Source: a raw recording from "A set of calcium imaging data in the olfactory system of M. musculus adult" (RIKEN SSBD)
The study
In vivo two-photon GCaMP imaging (Olympus FV1000) of the adult mouse olfactory system, from sensory neurons to mitral/tufted cells. The collection compares activity during nasal airflow (natural breathing, artificial sniffing or continuous flow) and during odors at several dilutions. This is one recording of many and was not chosen for what it shows; it may be uneventful.

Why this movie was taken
It belongs to a series pairing benzaldehyde or valeraldehyde (1:100) with periodic or continuous airflow. Here the labels suggest benzaldehyde 1:100 with periodic airflow, one artificial sniff per 0.6 s (inferred). The signal is from mitral/tufted cells, probably dendrites in glomeruli (inferred); GCaMP variant and mouse genotype are not given. Both panels show the same 509 x 24 µm strip, 0.66 µm per pixel. Top: fluorescence in gray, lightly smoothed. Bottom: dF/F against the mean of 39-44 s, 4 µm blur: black no change, red +30%, yellow +80%, white +150% or more, blue -25%, cyan -50%. Frames are 0.106 s apart, each the mean of 3 scans, covering 39.0-80.8 s of an 81 s recording. Stimulus times are unknown. There is no motion or bleaching correction, so tissue shifts or focus drift can mimic changes; detector offset was not subtracted.

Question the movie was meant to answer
Does mitral/tufted cell calcium signal change during periodic airflow and odor, and if so when and where along the strip?

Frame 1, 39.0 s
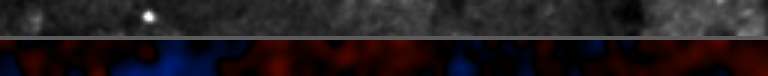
Mitral and tufted cells are the output neurons of the olfactory bulb, and this strip probably crosses their apical dendritic tufts in several glomeruli. In each glomerulus, axons from sensory neurons that share one odorant receptor release glutamate onto those tufts, while periglomerular and other local interneurons excite or inhibit them. Calcium enters the dendrites through glutamate receptors and voltage-gated channels, so GCaMP reports synaptic drive mixed with spiking. Sensory neurons in rodents are known to respond to airflow pressure as well as odorants, so each artificial sniff could drive the tufts even in clean air. The experiment asks how benzaldehyde adds to, reshapes or suppresses that rhythm, glomerulus by glomerulus.

At present the network sits near its reference level. Diffuse GCaMP-labelled neuropil is strongest toward one end, beside a dark gap that may be a blood vessel; a compact bright body about 8 µm across could be a small soma or a dendrite cut crosswise. Calcium signal is only slightly above the reference in broad patches and slightly below it around the bright body. No glomerulus-sized domain is strongly active. One frame cannot separate these weak differences from noise, sniff-locked ripple or slight tissue movement, and resting brightness reflects expression as much as activity.

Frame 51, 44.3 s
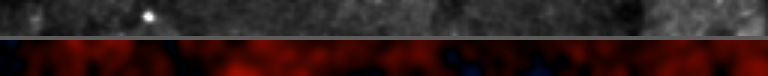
The mitral/tufted network is following a steady clock rather than mounting an odor response. GCaMP signal rises and falls every 0.60 s along the whole strip, the inferred sniff period, by about 3-6% either way in most tufts and up to 14% beside the bright body and at the far end. Each air pulse probably excites sensory neurons directly: their sensitivity to air pressure is thought to be the main source of breathing-locked activity in the olfactory bulb [PMC8007577], and airflow alone drives sensory axons in about half of glomeruli [PMC13116878]. In recordings of the same strip under continuous airflow this ripple is absent, which ties it to pulsed flow.

The tufts do not peak together. Neuropil around the bright body leads the brightly labelled neuropil beyond the dark gap by about 0.15 s, as glomeruli with different input timing might; single frames can therefore make the two look opposed. The bright body shifts by only about 0.15 µm with each pulse, so movement probably contributes but is unlikely to make the whole ripple. No glomerulus shows a sustained response.

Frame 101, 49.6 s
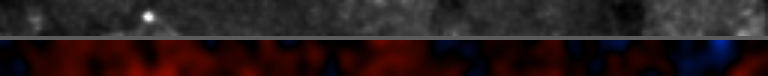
The mitral/tufted network keeps following the air pulses, with no odor response. The 0.60 s ripple in GCaMP signal continues at almost the same size in every part of the strip and with the same order of peaks, so the airflow-driven glutamate release onto the tufts is neither adapting nor building up over some ten seconds. Such stability makes it a useful baseline against which any odor effect should stand out.

The faint oblique process beside the bright body shows best at the local highs. It may be a dendrite gaining calcium with each pulse or one moving slightly into focus. Beyond the dark gap, part of the neuropil now reads below reference while most of the strip is up; since neuropil there peaks later in each cycle, this is better explained by its lag than by local inhibition.

Before the gap, a small patch about 20 µm wide brightened at 46.1 s, beyond its usual ripple, then fell back. A single cell or small dendritic bundle may have fired a brief extra burst on top of the shared rhythm.

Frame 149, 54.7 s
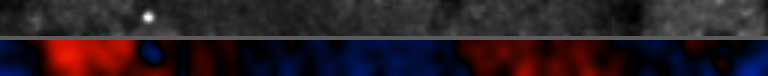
Mitral/tufted tufts in one glomerulus-sized domain have probably begun a real response, the first signal here to stand out from the ripple. GCaMP in the neuropil on the far side of the bright body, away from the dark gap, never swung by more than about 8% before; within a single 0.1 s step it is up by roughly 20-30% over 50-60 µm, with fairly abrupt borders. The middle of the strip sits slightly below reference, as it does at the low of each 0.6 s cycle, and a broader stretch just before the gap is up by nearly 10%, only just beyond its usual ripple.

Such patchiness fits benzaldehyde recruiting receptor-matched sensory axons, whose glutamate depolarizes one glomerulus's tufts while neighbours get little input so far. The sniff-locked ripple ran without a break right up to this moment, so the new signal is added to an unchanged airflow drive. Movement may explain the small dip at the bright body, but would less easily brighten this diffuse domain alone. Only persistence will show a sustained response.

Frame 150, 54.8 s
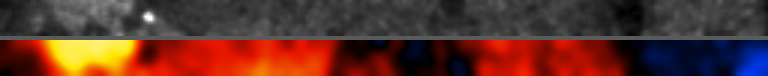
Benzaldehyde is probably now driving a synchronous volley through several glomeruli, which begin at slightly different times. In about 0.1 s, the mitral/tufted tufts in the domain that rose first go from roughly +20-30% to +80% or more. The neuropil on the gap side of the bright body, at or below reference a moment ago, jumps to about +30-50% over some 115 µm and stops at a sharp border; its earlier dip was the low of the sniff ripple rather than suppression.

Such a fast rise fits sensory axons releasing glutamate together, with dendritic spikes and calcium channels amplifying the input. Differences in receptor affinity or local inhibition could set the lag and size. Air pulses alone produced only a few percent for the preceding 15 s, and the same odor gives the same pattern at this time in a repeat recording, so a chance airflow-evoked burst is unlikely. The bright body and dark gap barely shift.

The stretch just before the gap also joins, rising to about +23% over some 85 µm, well above its ripple, while tufts between it and the second domain stay near reference. Beyond the gap the neuropil is near the low of its usual cycle.

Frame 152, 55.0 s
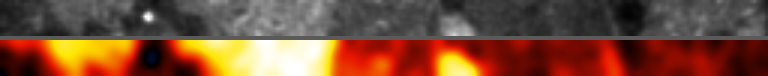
Benzaldehyde is probably recruiting glomeruli in sequence, about 0.1 s apart, each at its own strength. Tufts in the second domain do most of their rise by 54.9 s, and GCaMP there now reaches about +140-150% at its core; the first domain already falls, from about +80% to +60%. A third group, about 25 µm wide at the strip's edge, rises last, from near reference through roughly +40% to +100%, and may be the rim of a glomerulus lying mostly outside the strip.

Staggered starts fit receptors of differing affinity, with dendritic spiking amplifying the glutamate drive, while early local inhibition or a brief input may cut the first domain short. The oblique, sharp border of the second suggests a glomerular edge; tissue around the bright body falls back toward reference, so it probably lies between glomeruli.

The stretch before the gap eases from +23% to +15% as neuropil beyond it climbs from below reference to about +14%. Both exceed their sniff ripple, and a repeat recording and a continuous-airflow one show the same broad wave at odor onset, so this is probably weak, brief recruitment rather than focus shift. A thin oblique process along the gap's edge also gains about 30%.

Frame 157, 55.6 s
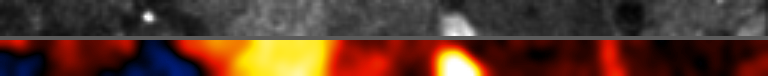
Mitral/tufted tufts in the second glomerulus are being driven in separate volleys. Their GCaMP signal falls from about +140% to roughly +50% by 55.4-55.5 s, then doubles to about +95% at 55.6 s within the same sharp border and is still rising. The second upstroke comes one 0.6 s cycle after the first, so glutamate release is probably gated by each air pulse or by odor that itself arrives in pulses; the same glomerulus also beats at 0.6 s under continuous airflow, which leaves pulsed odor delivery open. The first domain decays steadily without a second rise, through brief input, adaptation or inhibition.

The small third group reaches +150% or more by 55.1 s and stays high with crisp borders, though the display tops out there and hides part of its ripple. It could be a large soma, since calcium clears slowly from somata; continued firing could also sustain it.

Tufts between these two join briefly at 55.1-55.2 s, up to about +60%, followed by neuropil beyond the gap (+23%) and the far end (+40%) at 55.3 s. Tissue around the bright body drops below reference, through inhibition or slight focus drift.

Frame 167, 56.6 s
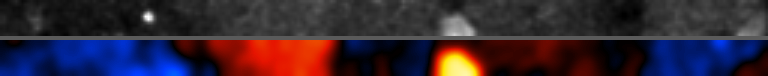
Mitral/tufted tufts in the second glomerulus are still driven in repeated volleys, probably benzaldehyde-evoked glutamate release renewed with each 0.6 s pulse. Their GCaMP signal peaks near +120% at 55.7 s, falls to about +45% at 56.0 s, peaks again at almost the same height, +115%, at 56.3 s and drops to about +32% at 56.6 s. Full repeats at one-cycle spacing make the link to the pulses strong, and the deep troughs show calcium clearing between volleys.

The first domain instead falls from about reference to 15-20% below and shows no volley at 56.3 s; even the sniff ripple it had before the odor is fading. Benzaldehyde repeats, with periodic or continuous airflow, show this switch, and valeraldehyde does not, so drift or bleaching is an unlikely cause. Lateral inhibition, adaptation or loss of tonic input could explain it; in other imaging of these cells, suppressed calcium nearly always went with suppressed glutamate input [PMC8059884], which favours lost input.

The third group ripples in step with the second but only shallowly, easing to about +100%. That fits slow clearance from a large soma. Neuropil beyond the gap slips to about 10% below reference.

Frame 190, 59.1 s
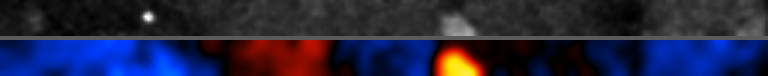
Mitral/tufted tufts in the second glomerulus still fire a volley on every cycle, but each is weaker than the last. Their GCaMP signal peaks at 57.0, 57.6, 58.2 and 58.8 s, about 0.6 s apart, at roughly +90%, +73%, +73% and +55%, while the troughs ease only from about +26% to +15%. The volleys themselves therefore shrink, as receptor adaptation, vesicle depletion or growing inhibition would produce while odor pulses keep coming.

The first domain shows no such rhythm. It settles about 20% below reference, right up to the oblique border of the active glomerulus, and its former sniff ripple of 6% is down to under 1%. Loss of pulse-driven input, or inhibition strong enough to mask it, would do this; a small focus shift would not remove a rhythm. The bright body stays sharp and in place.

The third group ripples shallowly and declines to about +80% in the troughs, still fitting slow somatic clearance. At the far end beyond the gap, a small patch rises on every cycle, at 57.1, 57.7, 58.2 and 58.9 s, about 0.1 s after the second glomerulus, so its recruitment is weak but regular.

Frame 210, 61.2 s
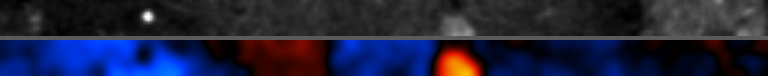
Benzaldehyde drive to the second glomerulus fades and then stops, most likely because odor delivery ends near 61 s. Mitral/tufted tufts there peak at about +45-50% at 59.4 and 60.0 s and +36% at 60.6 s, still 0.6 s apart, but no volley follows: at 61.2 s GCaMP is down to about +9%. The earlier shrinking of the volleys looks like adaptation during the stimulus; the missing one is more abrupt.

Several regions change in the same 0.3 s. The third group steps from about +100% to +50%, tufts between it and the second glomerulus drop from about -5% to -13%, and neuropil beyond the gap recovers from 20% below reference to near it. Neighbouring tufts make a similar step at this time in the other recordings of this strip, with either odor and either airflow, which fits a programmed odor offset better than separate local events. The recovery beyond the gap could be release from inhibition or returning airflow drive.

The first domain stays about 20% down and does not recover with the offset, and its bright body does not move.

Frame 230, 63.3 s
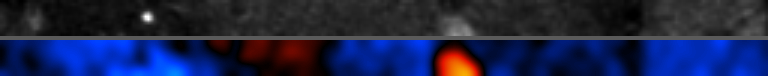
Benzaldehyde drive to the second glomerulus has given way to a small ripple, probably because the odor has ended. Mitral/tufted tufts there rise to only about +13-16% at 62.3 and 63.0 s and fall to about +5% between, with part of the domain at reference. The rhythm keeps the 0.6 s period and the phase of the earlier volleys, so air pulses probably go on driving these tufts, perhaps with leftover odor.

Neuropil beyond the gap also resumes a regular 0.6 s swing, between reference and some 15% below. The air pulses thus still reach the bulb, yet tufts between the second glomerulus and the third group, which rippled by 6% before the odor, now show almost none and sit about 14% low; the first domain is equally flat at about 20% low. Airflow drive has been lost selectively, through sensory adaptation, lasting inhibition or both, and focus drift would not remove a rhythm from some glomeruli while sparing others.

The third group rebounds briefly to about +75% at 61.4 s, then eases to about +45-50%, as slow somatic clearance would allow.

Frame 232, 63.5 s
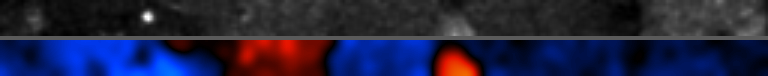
Mitral/tufted tufts in the second glomerulus receive another small volley, probably airflow-driven glutamate release after the main odor response. Within about 0.2 s their GCaMP signal climbs from roughly +5% to +16% across the domain, mostly by 63.4 s. This is one 0.6 s cycle after the rise at 63.0 s, so the rhythm is unchanged, though leftover odor and clean airflow cannot be told apart as its cause.

The tufts beyond its sharp border, toward the third group, stay about 14% low and flat, so the drive remains glomerulus-specific. A small bright structure near the opposite border also becomes clearer, leaving room for a slight focus shift.

Neuropil beyond the gap recovers from about -17% to -6%, its usual swing with each air pulse, so shared airflow drive explains it. The third group instead declines to about +38%, probably through slow calcium clearance without fresh input. The first domain remains suppressed and does not follow the pulse.

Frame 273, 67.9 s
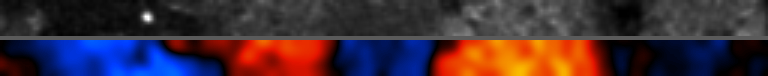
Mitral/tufted tufts in a previously quiet glomerulus are being recruited in growing volleys. The stretch just before the dark gap sits slightly below reference until about 66.5 s, flickers up at 66.7 s, reaches about +15% at 67.4 s, falls back, and by 67.9 s is up about 50%, with brighter spots, over some 85 µm with fine, process-like texture and sharp borders. Steps of one 0.6 s cycle mean the air pulses gate this drive; sensory glutamate release with dendritic spiking is the probable source.

A repeat recording with the same odor and airflow shows the same build-up at this time, so a spontaneous burst is unlikely, while continuous airflow or valeraldehyde gives no such volleys. Because this domain responded only weakly at odor onset, slowly recovering sensory axons, rebound from inhibition or late-arriving odor all remain possible.

The second glomerulus, rippling up to about +25% since 63.5 s, reaches about +30%. The first domain stays suppressed. The third group holds near +50-65% through most of this interval, so its earlier decline was not simply clearance without fresh input, then dips to about +40% as the adjoining tufts brighten, suggesting a separate cell or glomerulus.

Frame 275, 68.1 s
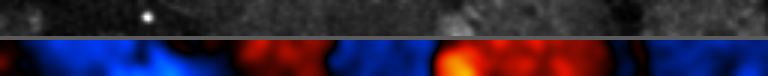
Mitral/tufted tufts in the newly active glomerulus are already clearing calcium, as expected between sniff-gated volleys. Their GCaMP signal falls from about +50% to roughly +20% within 0.2 s, as glutamate release and dendritic spiking probably subside together. The preceding, weaker volleys fell back in the same way, so this trough alone does not say that the drive has ended.

The third group does the reverse: at this glomerulus's border it climbs from about +40% to +55-65% and stands out as a compact, rounded body. Its delayed rise, also seen in the first response, fits a soma filling with calcium after neighbouring tufts. An external tufted or other juxtaglomerular cell is a good candidate, but delayed excitation of a separate cell is possible. Its earlier easing was therefore weak evidence for independence from the adjoining tufts.

The second glomerulus falls to about +15% while neuropil beyond the gap drops to about 10% below reference, both on their usual 0.6 s cycle. The first domain remains suppressed.

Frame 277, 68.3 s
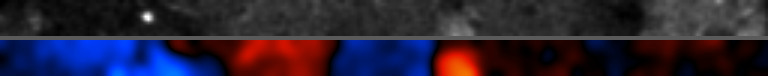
Mitral/tufted tufts in the newly active glomerulus have nearly finished clearing calcium, reaching the trough between volleys. Their GCaMP signal falls from about +20% to within a few percent of reference by 68.3 s, as thin dendrites with a large surface for their volume could allow once input pauses. Calcium drops almost to rest each time, so glutamate release must stop between air pulses rather than run on at a lower level.

The compact third group eases only to about +40-50%, keeping its sharp outline while the tufts around it go quiet. That supports a separate soma clearing calcium more slowly, though continued firing would look similar.

Neuropil beyond the gap does the opposite, rising from about 10% below reference to slightly above it. It has swung this way with each air pulse all along, and in each cycle it peaks about 0.2 s before the tufts on the near side of the gap, so the apparent swap is a difference in timing between two driven regions rather than tissue slipping through focus. The second glomerulus recovers slightly, to about +18%, while the first stays suppressed.

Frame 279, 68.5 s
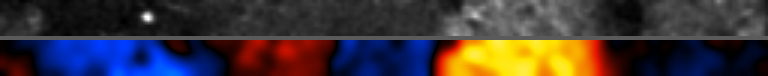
Mitral/tufted tufts in the glomerulus just before the gap fire another, stronger volley. Within 0.2 s their GCaMP signal climbs from near reference through about +40% to +75-90%, filling the same sharp borders. It comes 0.6 s after the 67.9 s high and continues a series in which each volley outgrows the last, so air pulses are gating glutamate release onto these tufts, with dendritic spikes probably amplifying it. Facilitation, recovery of sensory axons or lifting inhibition could explain the growth from pulse to pulse.

The compact third group gains only modestly, to about +65%, and no longer outshines the tufts, as its earlier delayed filling would predict. Neuropil beyond the gap is slightly above reference at 68.4 s and dips just below by 68.5 s, again peaking ahead of these tufts. That fixed lag, with the bright body and gap in place, makes a simple focus shift unlikely.

The second glomerulus slips to about +15% instead of rising, so the strong drive is specific to the glomerulus before the gap. The first stays suppressed.

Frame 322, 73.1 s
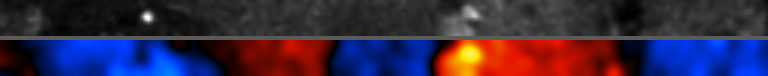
Mitral/tufted tufts in the glomerulus just before the gap fire a full volley on every air pulse. Their GCaMP signal peaks at 69.2, 69.7, 70.3, 70.9, 71.5, 72.1 and 72.7 s, growing from about +100% to a plateau near +130-140%, with troughs of some +15-35% between. The 0.6 s spacing makes pulse-gated glutamate release almost certain; growth and then saturation fit facilitation or lifting inhibition on top of it. After 72.7 s the signal only falls, to about +27% by 73.1 s.

The tufts now peak about a quarter of a second later in each cycle than they did in their ripple before the odor, so this is not simply the old clean-air drive made larger.

A small bright structure at this glomerulus's edge, just above the compact third group, swings with the tufts to +145% but clears more slowly, holding about +80% at 73.1 s. It stayed near +30% when the third group was strongest, so the two are different structures; the third group itself reaches only about +80% here.

Neuropil beyond the gap keeps its ripple until 72.6 s, then sinks to about -20%. The second glomerulus ripples up to about +30% and the first stays suppressed.

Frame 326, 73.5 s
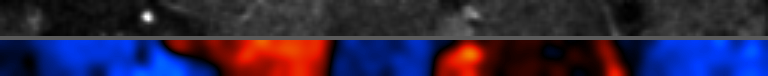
Mitral/tufted tufts in the glomerulus just before the gap are clearing calcium without a fresh volley. Their GCaMP signal falls steadily from about +27% to +3% in 0.4 s, as expected once glutamate release and dendritic spiking stop. The 0.6 s series would have put a high near 73.3 s, so the drive has ended. Neuropil beyond the gap has lost its own 0.6 s swing at the same moment and stays about 20% low. It makes this step near 73.0 s in every other recording of the strip, including those with continuous air, so the nasal airflow itself has probably been turned off; part of the resting calcium there seems to depend on it.

The second glomerulus does the opposite, climbing from about +17% to +31% within its borders, perhaps freed from inhibition that the airflow had sustained.

The bright structure at the glomerulus's edge falls from about +80% to +40% and the neighbouring third group from about +50% to +25%, both outlasting the tufts. A thin oblique process along the gap's edge, which pulsed with these tufts, holds near +15-20%: perhaps a dendrite that stays active, or one slipping into focus. The first domain stays suppressed.

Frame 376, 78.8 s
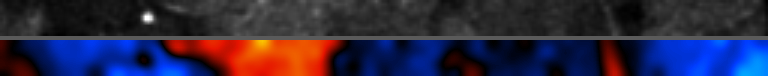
Mitral/tufted tufts across the strip have lost the sniff rhythm: no part shows a clear 0.6 s swing any longer, as expected if the pulsed airflow has stopped. In the glomerulus just before the gap GCaMP signal slips to about 5% below reference and stays there without a volley. Neuropil beyond the gap stays about 24% low and sinks to nearly 40% low at the far end, so tissue that had followed the air pulses most faithfully loses much of its resting signal without them.

The bright structure at the glomerulus's edge fades within about two seconds, while the compact third group lingers near +20-30% until about 76 s, flickers near 78 s and is almost at reference by 78.8 s. This plateau and late drop suit weak continued firing that then stops better than simple calcium clearance.

The second glomerulus climbs irregularly to about +35-50%, with slow swings of about a second instead of the former rhythm, so its activity no longer depends on the pulses; disinhibition or intrinsic bursting could drive it. Slow focus drift could also raise it. The gap-edge process stays near +15% while adjacent tufts go quiet. The first domain stays suppressed.

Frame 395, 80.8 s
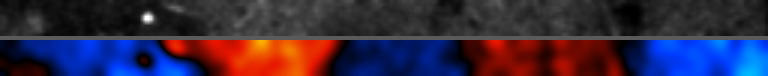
Mitral/tufted tufts in the glomerulus just before the gap become weakly active again. Their GCaMP signal creeps from about 5% below reference to slightly above it by 80.2 s, then steps to about +15% by 80.5 s and holds there at 80.8 s, across roughly 90 µm and nearly the same borders as the earlier volleys. There is no 0.6 s rhythm in it, so it is unlike the pulse-gated drive; a slow build-up followed by a step suggests easing inhibition or intrinsic bursting that recruits the tufts together. A repeat recording with the same odor and airflow shows a similar rise about half a second earlier, which argues against chance and against focus drift.

The compact third group does not join but slips to reference or below, so its coupling to these tufts is not obligatory.

The second glomerulus stays between about +35% and +50%, while the first domain and the neuropil beyond the gap stay low. The recording ends with glomerulus-specific activity that outlasts the air pulses.

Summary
Sensory axons sharing one odorant receptor excite mitral/tufted tufts within a glomerulus, while local interneurons shape the output. GCaMP reports the resulting dendritic calcium. From 39 to 54.6 s every part of the strip rippled at 0.60 s, by about 3-14%, probably through airflow-sensitive sensory neurons. From 54.7 s, two glomerulus-sized domains and a compact third group rose within about 0.3 s, the second domain reaching about +140%, most likely on benzaldehyde arrival. The second domain then fired a volley every 0.6 s, shrinking to about +36% by 60.6 s, and stopped near 61 s, when several regions stepped together, probably at odor offset. The first domain instead fell about 20% below reference, lost its sniff ripple and stayed so to the end. From 66.7 s a glomerulus just before the dark gap, only briefly raised at onset, fired growing volleys on each 0.6 s pulse, up to about +140%, ending at 72.7 s. Near 73 s the rhythm vanished everywhere, probably because airflow stopped, and neuropil beyond the gap fell to about -24%. The second domain then rose to +35-50%, and the glomerulus before the gap crept to +15% by 80.5 s.

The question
Yes. Mitral/tufted calcium changes with both periodic airflow and odor. Airflow alone gives the 0.60 s ripple along the whole strip; it is absent in two continuous-airflow recordings of the same strip and present in all four periodic ones. Odor gives the responses from 54.7 to about 61 s; a repeat with the same odor matches them, and valeraldehyde gives a different pattern in which the first domain keeps firing. The second domain's 0.6 s volleys also occur under continuous airflow, so pulsed odor delivery may set them. The late volleys before the gap, 66.7-72.7 s, need benzaldehyde and pulsed airflow together in this set of recordings. Movement is small, about 1 µm over the recording, and cannot explain a rhythm lost in some glomeruli and kept in others. Stimulus times are inferred from these steps, not logged.

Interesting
1. The first domain switches from strong excitation to a deficit lasting over 20 s and stops following air pulses that still drive neuropil beyond the gap. All three benzaldehyde recordings show the deficit, so drift or bleaching is unlikely; high confidence in the effect, low in its cause. Lost sensory input is favoured, since suppressed calcium in these cells usually goes with suppressed glutamate [PMC8059884]; lateral inhibition remains possible. Test with glutamate imaging on the tufts, imaging of sensory terminals and local GABA receptor block.

2. The glomerulus before the gap fires its strongest volleys some 6-12 s after the probable odor offset, growing pulse by pulse. The repeat recording reproduces this at the same time; continuous airflow and valeraldehyde do not. Sensory axons recovering from over-stimulation, release from inhibition or late odor could explain it. Test with logged valve times, varied odor duration and airflow stopped early.

3. The compact third group and a small bright structure beside it are separate: the first dominates during odor, the second pulses with the late volleys, and both clear calcium more slowly than the tufts. Each may be a juxtaglomerular soma or thick dendrite; moderate confidence for distinct kinetics, low for identity. Test with a z-stack, sparse labelling and targeted patch recording.

